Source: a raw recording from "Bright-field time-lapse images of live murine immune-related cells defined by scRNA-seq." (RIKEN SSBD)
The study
The depositors filmed single live mouse cells in bright field, then isolated them with an automated cell picker and profiled them by single-cell RNA sequencing, which gave each cell its type. One set covers three cell lines (T cell, leukemia, hematopoietic progenitor); another covers primary blood CD4+ T, CD8+ T and B cells.

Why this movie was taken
It is one recording of many in a collection pairing live images with sequencing-defined cell types. This cell was assigned to the hematopoietic progenitor line; the lines were apparently imaged as a mixture (inferred from the file name). No treatment, stimulus or control is recorded; medium, temperature and substrate are unknown. Single panel, greyscale transmitted light, Nikon Ti2-E, 20x objective, one focal plane, no reporter: brightness is optical contrast and depends on focus. 30 frames, 1 min apart, 0 to 29 min. The field is a 32 x 32 µm crop, enlarged 4x to 0.08 µm per pixel, with fixed contrast and no frames dropped or averaged. The crop appears re-centred on the cell in each frame (inferred), so travel cannot be measured and other objects may seem to shift. Any other cell in view is of unknown type.

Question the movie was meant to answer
What do the shape, outline and internal texture of this cell look like over 29 min, and do they change? (The record states no specific question; this wording is inferred.)

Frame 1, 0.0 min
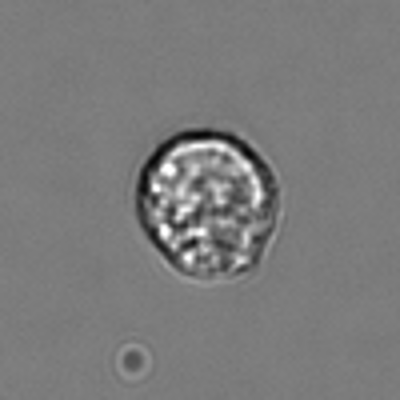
This is a single mouse hematopoietic progenitor-line cell, a blood-forming precursor type that normally proliferates in suspension or loosely attached. In cells of this kind, an actomyosin cortex under the plasma membrane holds the body round against internal pressure. Local loosening of that cortex, or actin polymerisation beneath the membrane, lets the edge bulge or extend. Inside, a large nucleus usually leaves limited cytoplasm for mitochondria, endosomes and lipid droplets. With no stimulus recorded, the movie follows the cell's spontaneous behaviour: whether its cortex stays quiet or remodels, and how its organelles shift, before sequencing gives it an identity.

At the start the cell looks intact and probably alive, about 11–12 µm across, with a continuous, sharply refracting margin. It is nearly round but not symmetrical: one side is a smooth arc, while the opposite end is flatter and slightly angular, with a shallow notch and a thinner, fainter rim. That end may be a low protrusion or a weakly tensed stretch of cortex; one frame cannot separate these. Strongly refractile granules, probably vesicles or lipid droplets, crowd one flank and the angular end. The smoother, less granular region under the arc could be the nucleus, but no nuclear boundary is clear, and there is no cleavage furrow.

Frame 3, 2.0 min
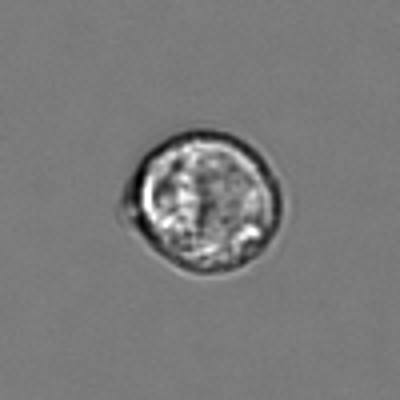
The cell is remodelling its edge within a minute or two, so its cortex is not quiet. The notch at the angular end is gone by 1 min, when a thin, faint margin bulges from the flank beside it. By 2 min that flank has rounded up under a more even rim, and a small pointed protrusion sits on the opposite flank. This would fit local actin-driven extension or a weak bleb, followed by actomyosin retraction that restores the round shape. The turnover argues against a fixed weak patch of cortex.

The interior is rearranged too: refractile granules now lie mainly along the protrusion-bearing half and in one cluster near the far margin, beside a smoother zone that may be the nucleus. Because so much shifts together, the loosely held cell may also have rolled, carrying the same protrusion to a new position; one-minute sampling cannot separate rolling from new protrusion. Overall diameter is little changed, giving no sign of swelling or lysis.

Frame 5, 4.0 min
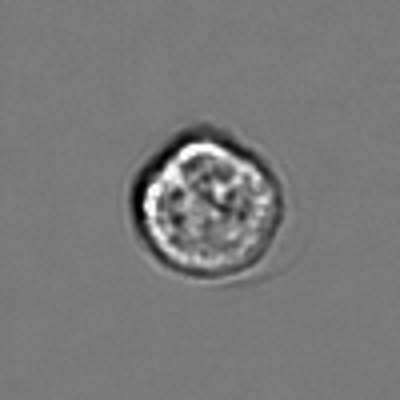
The cell is deforming its edge on one side, while a second, much fainter contour appears beyond the other. By 3 min the pointed protrusion is no longer visible and the outline is nearly round, though one flank has a weaker, uneven rim. By 4 min a broad dome with granular contents rises between two flattened shoulders, while from the roughly opposite margin a faint, smooth-edged veil reaches about 2 µm out; a blurred trace of it was present at 3 min. The dome probably forms where actomyosin tension on the shoulders squeezes cytoplasm toward a softer stretch of cortex. The veil contains no visible organelles, which fits a thin actin-driven sheet or a fresh bleb. However, it is blurred at 3 min and its edge is a broad, gently curved arc, so it could equally be the rim of a second cell lying at another height.

Rolling may still contribute to the dome, since the granules are rearranged again and the cluster near the margin is no longer recognisable. The main body has kept its size.

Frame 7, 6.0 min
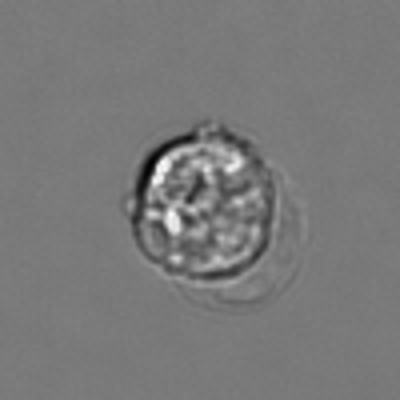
A second cell is probably coming into view beside or behind the first, while the first goes on remodelling its own edge. By 5 min the dome had flattened into an oval outline, consistent with actomyosin retraction, while only a narrow, faint contour skirted one flank. By 6 min a pale veil reaches about 3 µm beyond the margin across a broad sector. Its edge follows part of a circle about 11 µm across, the size of a whole cell, and between 5 and 6 min it has moved round the flank, which a neighbour at another height explains more easily than a sheet growing from one site. An actin-driven ruffle or a very broad bleb remains possible; the nested edges could be folds or optical fringes.

Elsewhere on the first cell, a small irregular tuft sits near the former dome and a tiny bead on one flank. Beside the bead, a smooth, organelle-poor lobe has a thin rim, as expected if membrane has bulged where cortex support is weak. The refractile granules that lined one flank at 5 min are now scattered in clusters, through transport, rolling or a focus change. Multiple blebs could also signal early stress or apoptosis, but the body remains about 11 µm across, without obvious shrinkage or fragmentation.

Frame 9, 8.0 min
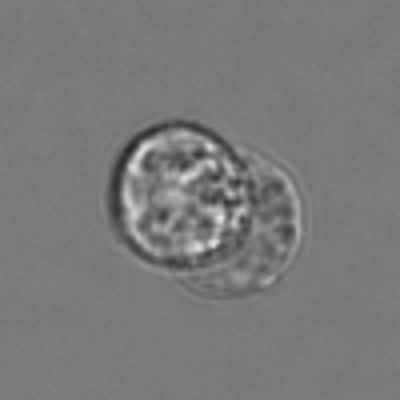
A second cell is emerging from beneath or above the first and coming into focus. By 7 min the tuft, bead and smooth lobe on the first cell are gone, leaving a more even rim there, while small granules appear inside the previously empty veil. By 8 min this pale, granular region reaches roughly 4 µm past the body with a sharper margin. At both times its edge fits the outline of a full-sized cell, offset by about 3 to 4 µm, while the first cell stays about 11 µm wide. The new granules are therefore probably the neighbour's own organelles becoming visible.

At 8 min the first cell's rim is broken up by granules where the two overlap, as expected when the organelles of two cells are seen through each other. One cell driving cytoplasm into a broad lobe, as in amoeboid polarisation of other leukocytes, would look similar at its edge, but should draw volume from the body, and the body has not visibly shrunk. Loss of the small blebs weakens the apoptosis reading for the first cell.

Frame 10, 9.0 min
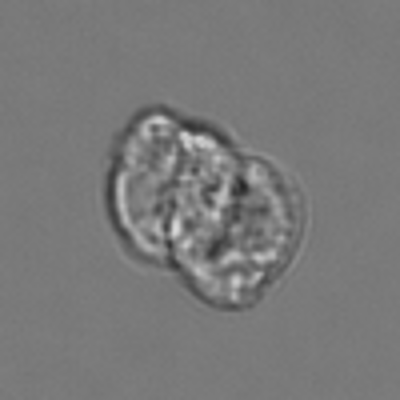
The two cells now overlap so closely that they share one lobed outline. The composite is about 17 µm long, with opposing notches where the two margins meet and an internal crease running from one notch. The first cell's closed rim can no longer be followed through the granular middle, while the second cell has a stronger margin and refractile clusters of its own, so it has probably come closer to the plane of focus. A small new bulge at the far end of the first cell shows that its cortex is still remodelling, and a thin fringe still skirts the second cell.

A single cell whose cortical tension relaxed as cytoplasm and organelles redistributed into a lobe could also look lobed, but the projected area is now well over a third larger than at 4 to 5 min, and both ends keep the curvature of a whole cell. A cleavage furrow could also make paired notches, but no mitotic chromosomes or separating nuclei are visible, so division is unsupported.

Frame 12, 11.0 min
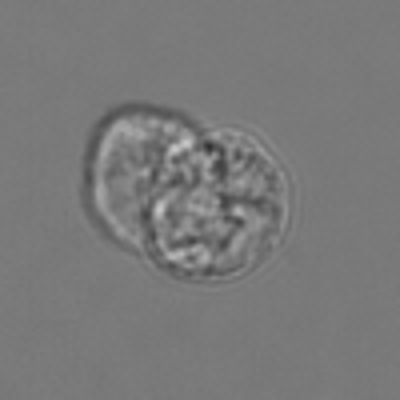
The two cells now stand out separately, one partly overlying the other. By 10 min two curved margins cross in the shared middle region, and by 11 min the second cell is nearly circular and about 11–12 µm across, with a rim that continues over its neighbour. One cell pushing cytoplasm outward should have shrunk its body, yet both parts are full-sized. Their rims also differ, one thick and dark, the other thin and fringed, as expected for cells at different heights. The thick-rimmed partner lies on the side of the first cell and keeps its kind of rim, so it is probably the original.

Where they overlap, the granules of both cells are superimposed, so texture there cannot be assigned to either. Recently divided daughters remain possible, but no division was seen.

The pair stays about 17 µm long, so they are not clearly separating. The first cell's bulge and shoulder notch have smoothed by 10 min, probably through actomyosin retraction.

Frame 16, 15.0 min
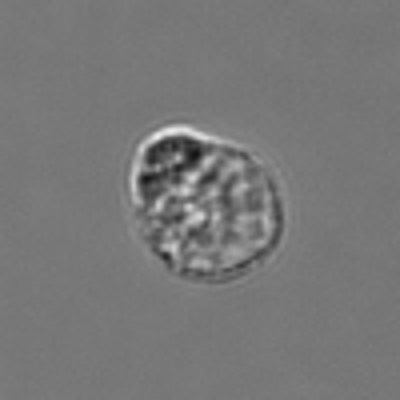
The two-cell reading gains support, because one partner fades while the other stays sharp and full-sized. The fading cell is smoother and softer by 12 min, only a broad faint outline at 13 min and gone by 14 min. Its outline fades without shrinking inward, so it probably moved out of the focal plane, perhaps by lifting off, as a weakly attached cell could. The cell that fades is the thick-rimmed one on the side of the original, while the one that stays lies where the newcomer emerged and gains contrast meanwhile. The remaining cell is therefore probably the newcomer, not the cell that began the movie, although the tight overlap around 9 min leaves some doubt. A thin, emptying lobe left behind by one crawling cell is less likely.

The remaining cell is itself remodelling. It is nearly round at 12 min and has a blunt corner at 13 min. At 14 min it pushes out a ragged, granular protrusion about 2–3 µm long on the side the neighbour had occupied. By 15 min a broad, smooth dome packed with granules stands nearby, probably the same protrusion reshaped as cytoplasm enters and cortical tension rounds it. Its strongly bright rim may mean that it sits at a different height.

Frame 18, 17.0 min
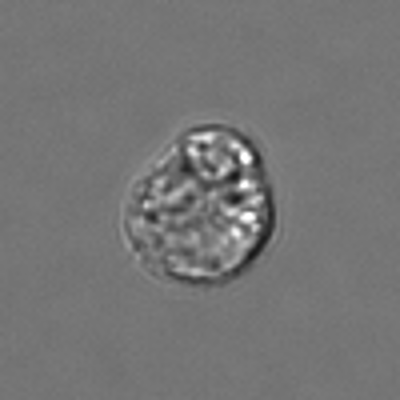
The cell is still remodelling its cortex, and the dome at 15 min was short-lived. By 16 min it has sunk into a broader oval outline and lost its bright rim, consistent with actomyosin retraction. At the far pole, a dark crease then sets off a smooth, granule-poor crescent, perhaps a fold, a thin lobe or the edge of the nucleus; it is gone a minute later.

By 17 min a blunt lobe stands on a neighbouring part of the margin, its flank lined with highly refractile vesicles or lipid droplets. A rounded, dark-edged compartment about 4 µm wide fills it. The granular contents argue against an empty vacuole, so this is probably a protrusion partly overlying the body, with the crease marking its base; a large macropinosome is less likely. The lobe may also be the old dome carried round by rolling, with the rim's switch from bright to dark reflecting a different height.

The body remains about 12 µm across, without shrinkage or fragmentation, so repeated protrusion still fits a live, active cell.

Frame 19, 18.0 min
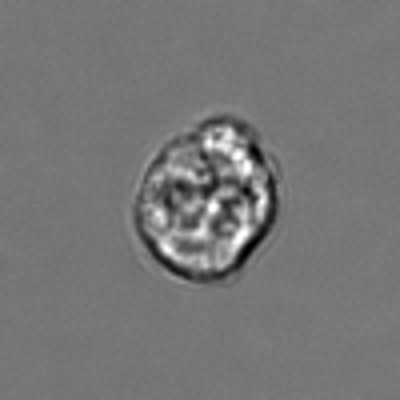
The cell has rounded up its main body while keeping the lobe as a narrower, more distinct knob. The flank that was faint and slanting at 17 min now carries a continuous curved rim, and the body has narrowed from about 12 to 11 µm as the knob pushes slightly further out, set off by a notch. This fits actomyosin tightening around the body and squeezing cytoplasm toward a less constrained patch, although a small height change could also strengthen the rim.

The 4 µm compartment no longer has a closed border. Bright vesicles or lipid droplets now pack the knob and its base, and a dark crease runs inward from the notch. This strengthens the reading of a protrusion that had partly overlain the body and now projects sideways, and weakens macropinosome. A very thin, organelle-free blister beside the knob is probably a fresh bleb or small ruffle. The coarser internal texture may reflect rolling or focus as much as organelle transport.

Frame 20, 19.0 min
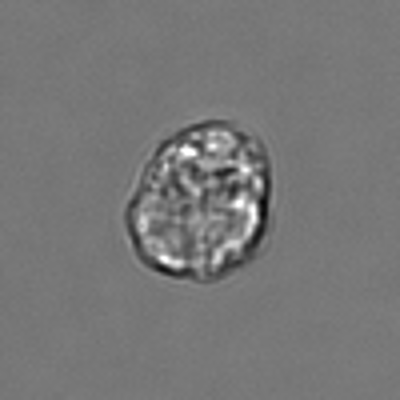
The cell has absorbed its knob into a broad, tapered end, so the protrusion widened at its base rather than simply pulling back. The notch and most of the inward crease are gone and one margin now sweeps over that end, yet the cell is still about 13 µm long and 11 µm wide. Probably the constricting cortex at the knob's base relaxed and cytoplasm spread across it; a roll that turned the knob to face the objective would look similar. The thin blister beside it has also gone, as expected of a short-lived bleb or ruffle.

At the opposite pole, the previously thick, continuous rim is interrupted by a small, faint-edged bulge, probably a new patch of weak cortex, and a shallow shoulder indents one flank. Refractile granules now lie mostly in the tapered half, while the other half is finer-textured inside its bright margin. That could be the nucleus displacing organelles, but no nuclear boundary is visible and focus may contribute.

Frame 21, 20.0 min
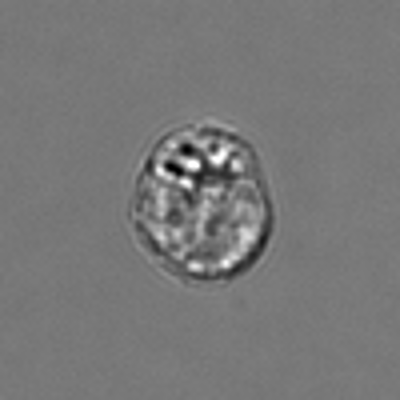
The cell has smoothed its outline while sorting its contents more sharply. The small bulge at the far pole is gone, with a continuous rim closed over it, and the flank's shoulder has flattened, as expected if cortical actin and myosin rebuilt there and pulled the membrane in. Overall size is nearly unchanged at about 12.5 by 11 µm, so the cell has neither swollen nor shrunk.

Strongly refractile bodies about 1 µm across, probably vesicles or lipid droplets, now crowd a cap about 4 µm deep in the tapered end. A dark, uneven band separates it from a finer-textured, rounded region filling the rest. This strengthens the idea that a large nucleus confines organelles to one side; dark spots in the larger region could be nucleoli, but no nuclear envelope is resolved. The band could instead be the base of the absorbed knob, folded over the body. The granules' abrupt gain in contrast probably owes something to focus or rolling, so rapid organelle transport cannot be assumed.

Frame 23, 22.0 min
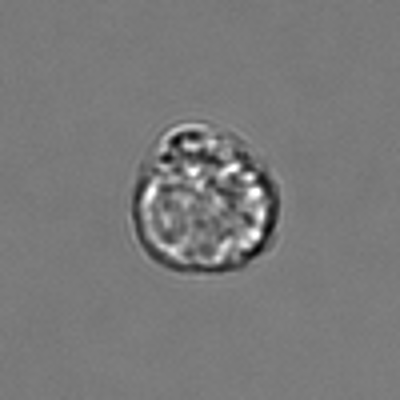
The cell keeps its organelle-rich end but narrows it again into a small dome, so this end seems to be a lasting weak or protrusive region rather than a one-off bleb. At 21 min a shallow shoulder indents one side of its base. By 22 min a cap about 4–5 µm wide has a bright rim, while the rest of the body has a thick, dark one. Probably actomyosin tightens around the body and pushes cytoplasm into the cap; the bright rim may mean that it sits at a different height, as at 15 min.

Refractile vesicles or lipid droplets, confined to the cap at 20 min, now also line one flank, and the dark band has broken up, so it was not a fixed barrier. The finer-textured region persists, strengthening the case for an off-centre nucleus, although rolling could also reveal the flank granules. Some polarised leukocytes gather organelles in a rear uropod, but without measurable travel this end cannot be called front or rear. At about 12 µm across, the cell shows no shrinkage.

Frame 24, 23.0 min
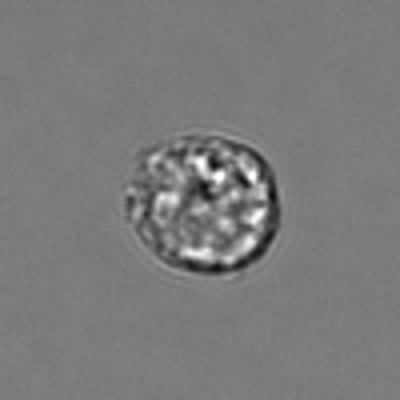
The cell has retracted its dome and loosened a different stretch of edge, so cortical weakness shifts within a minute. A low, continuous margin now closes over the dome's former site, as expected if actomyosin rebuilt there and pulled the membrane in. On the neighbouring flank, the thick dark rim of 22 min has become thin and broken, with a shallow, granular fringe about 1–2 µm deep outside a faint inner line. This is probably a low bleb or ruffle over locally weakened cortex, while the opposite side keeps its strong rim.

The retracted end had bulged on nearly the same side of the cell from 17 to 22 min, so it was a protrusive region that lasted about five minutes and then gave way, neither a one-off bleb nor a permanent pole. The cell could instead have rolled, carrying the dome round and partly flattening it. Refractile vesicles or lipid droplets now also lie across the middle, and the finer-textured region is hard to find; organelles may overlie the nucleus, but its proposed position is less secure. At about 12.5 by 11 µm, the cell shows no swelling or shrinkage.

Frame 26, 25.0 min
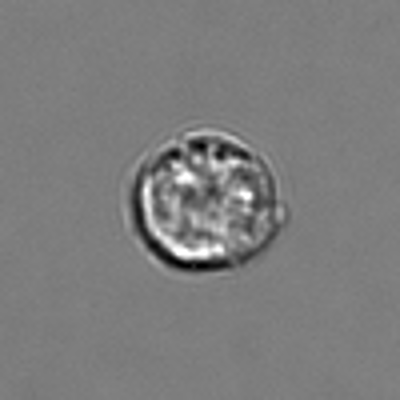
The cell is rounding up while its restless edge shifts to the other side. By 24 min the granular fringe is gone and a continuous rim closes that flank, as expected if actin and myosin rebuilt beneath the membrane and pulled it in. A shallow crescent with a faint inner line now skirts the opposite flank. By 25 min that crescent has mostly flattened, leaving a thin margin with a pale blister about 1 µm wide, probably a small bleb over briefly weakened cortex. The body is almost circular, about 11.5 µm across.

The thick rim has swung only part of the way round since 23 min: it thins beside the blister and extends along the other flank, but still covers much of the same arc. It does not follow the shifting protrusions closely, so rim thickness is a weak guide to cortical strength; tilt, height and illumination could explain much of it. The dark patches under a bright-edged arc may likewise be organelles at another height. The interior looks less sharply granular, but no nuclear boundary appears, and one small bleb without shrinkage gives little support for apoptosis.

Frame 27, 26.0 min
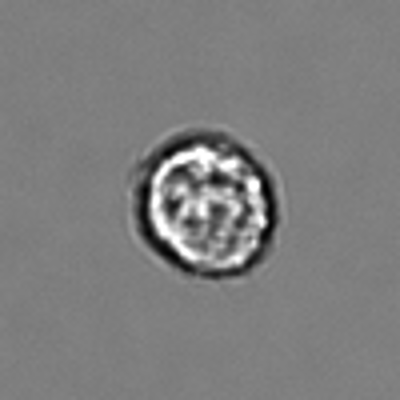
The cell has pulled in its last bleb and, for the moment, has no clear protrusion. The small blister of 25 min is gone, and a continuous dark margin with a bright inner line now surrounds the body, as expected if actin and myosin rebuilt beneath the bleb and drew the membrane back. The cell is still about 11–12 µm across, so it has not shrunk or swollen. It is not perfectly round: two opposite flanks are slightly flattened, and a faint fringe at one shoulder could be a very low ruffle.

The rim thickened on nearly every side within a minute, and the dark patches under the former bright arc disappeared with it. A change in the cell's height or tilt explains that more simply than cortex strengthening everywhere, though real rounding may contribute. The coarser mottling inside, with refractile granules along one flank, is open to the same caution; no nuclear boundary or condensed chromosomes can be identified.

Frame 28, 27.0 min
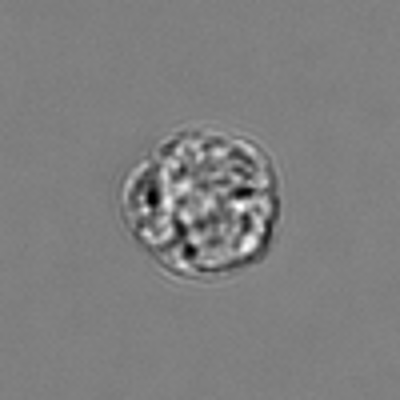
The cell has broken its brief rounded state by forming a granular lobe on one flank, close to the faint fringe seen at 26 min. The lobe is about 4 µm wide and 7 µm long. A notch marks one end of its base, an inward crease separates it from the body, and it extends only about 1 µm beyond the old margin. Most of it therefore probably overlies the body, like the lobe at 17 min. Locally weakened cortex filled by cytoplasm under actomyosin pressure would explain it, although rolling could have brought a hidden lobe into view. A tiny bump on the opposite flank may be a second weak patch.

The thick rim has nearly vanished except along one arc, which strengthens the view that it mostly reported height or focus, not cortical strength. The same shift could turn refractile vesicles or lipid droplets into the new dark spots, about 1 µm across, so these need not be new organelles or condensed chromatin. At about 12 µm across, the cell shows no shrinkage or fragmentation.

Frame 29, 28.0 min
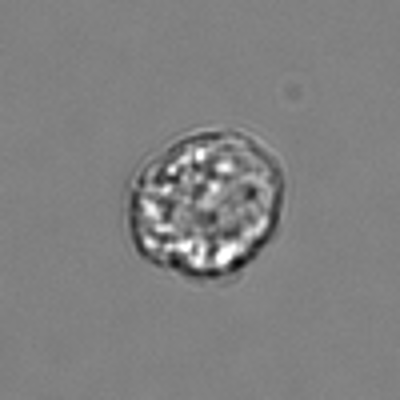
The cell has taken its granular lobe back into the body within a minute, another short-lived deformation. The notch and inward crease are gone and a nearly continuous rim encloses a slightly oval body about 12 µm across, as expected if actomyosin pulled the lobe's membrane in. Rolling could instead have turned the lobe out of view. The lobe's former flank still has a flattened shoulder with a faint fringe, and a very low blister, possibly a new bleb, sits beside the rim on another side.

Most of the dark spots of 27 min have been replaced by bright refractile bodies, while the rim has thickened again. Both changes fit a height or focus shift, supporting vesicles or lipid droplets over condensed chromatin. These bodies now form a broad peripheral arc around a finer-textured, off-centre region. This modestly revives the case for a nucleus displacing organelles, though no envelope is resolved. The body shows no shrinkage or fragmentation.

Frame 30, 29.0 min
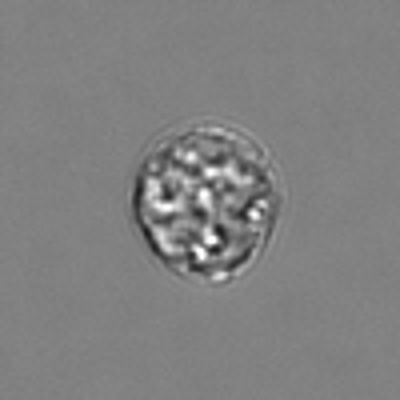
The cell ends the movie smoothly oval, about 12.5 by 11.5 µm, with its cortex still remodelling at a low level. The flattened shoulder left by the granular lobe has filled out, as expected if actomyosin tension evened the surface, although a slight roll would also hide it. Near the low blister of 28 min, a thin margin now lies up to about 1 µm outside a dark inner line, with a bright spot between them. This is probably the same shallow bleb or ruffle, slightly broadened, though focus could double the edge.

The arc of refractile vesicles or lipid droplets has broken into scattered clusters, and the finer-textured region is no longer distinct. The revived case for an off-centre nucleus at 28 min therefore does not hold up. The thick rim survives mainly on one flank, so tilt, rolling or focus probably explains much of this change.

The cell shows no shrinkage, fragmentation or division, so the repeated, reversible deformations still fit a live, active cell, with the identity uncertainty from the earlier two-cell episode remaining.

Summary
The movie probably follows two cells in turn: one for the first 8 min or so, then a neighbour that emerged beside it and remained. Each keeps returning to a round shape but does not hold it. In cells like these, an actomyosin cortex contains internal pressure; where it weakens, or actin pushes outward, the membrane protrudes until the cortex rebuilds. No molecule was labelled, so that mechanism is inferred.

The first cell began nearly round, about 11–12 µm across, with one angular end, and from 1 to 6 min formed a point, a dome and small blebs. A faint contour beside it from 3 min was probably the out-of-focus rim of a second cell: by 6–8 min its edge fitted a full-sized cell, while the first stayed full-sized, and by 9–11 min the pair spanned about 17 µm. The partner on the first cell's side then faded from view by 14 min. The remaining cell, probably the newcomer, formed domes, lobes and small blebs. One granular end bulged on nearly the same side from 17 to 22 min, and a lobe at 27 min was gone by 28 min. The cell was almost circular at 25 min and smoothly oval at 29 min, without visible division, fragmentation or sustained shrinkage.

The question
The movie answers the question partly. Outline clearly changes within each cell: nearly round with an angular end at 0 min and domed at 4 min in the first; knobbed at 18 min, almost circular with one small blister at 25 min and oval at 29 min in the second. The elongated, notched outline at 9 min is probably two overlapping cells, not one cell's shape. Each body otherwise stays about 11–13 µm across. Internal texture also changes from minute to minute, but rolling, height and focus could produce much of that, and no nucleus is resolved. The start and end probably do not show the same cell. Because the lines were apparently imaged as a mixture, the progenitor label may apply to only one of them, more likely the cell present at the end if picking followed the movie.

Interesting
1. Small blebs and lobes often come and go within a minute or two. In other cells, blebs expand in about 10–30 s and retract over 1–2 min (PMC4632591), so cortical weakening and repair fits; actin-driven ruffling also could. I am confident that the outline changes, but less sure of the mechanism, because rolling could move a protrusion. Other progenitor, T-cell and leukemia recordings in the collection also show changing outlines, so this behaviour does not mark one cell type. Seconds-scale 3D imaging of membrane and F-actin, with myosin or Arp2/3 inhibition, would separate the mechanisms.

2. Between about 3 and 14 min one cell probably slid out from another, and the original then left the focal plane. I hold the two-cell reading fairly strongly, and the exchange of identity moderately; one cell spreading and flattening is less likely. The uncropped movie, nuclear labels and z-stacks would decide it, and show which cell was sequenced.

3. Refractile bodies gathered in a cap at the bulging end at 20–22 min, then spread across the middle by 23 min as that end flattened. This could reflect brief organelle polarity or displacement by the nucleus, but confidence is low, since rolling could mimic it and rim contrast shows that height or focus varied. Lipid-droplet, lysosome and nuclear dyes in 3D, with a tracked surface mark, would test it.

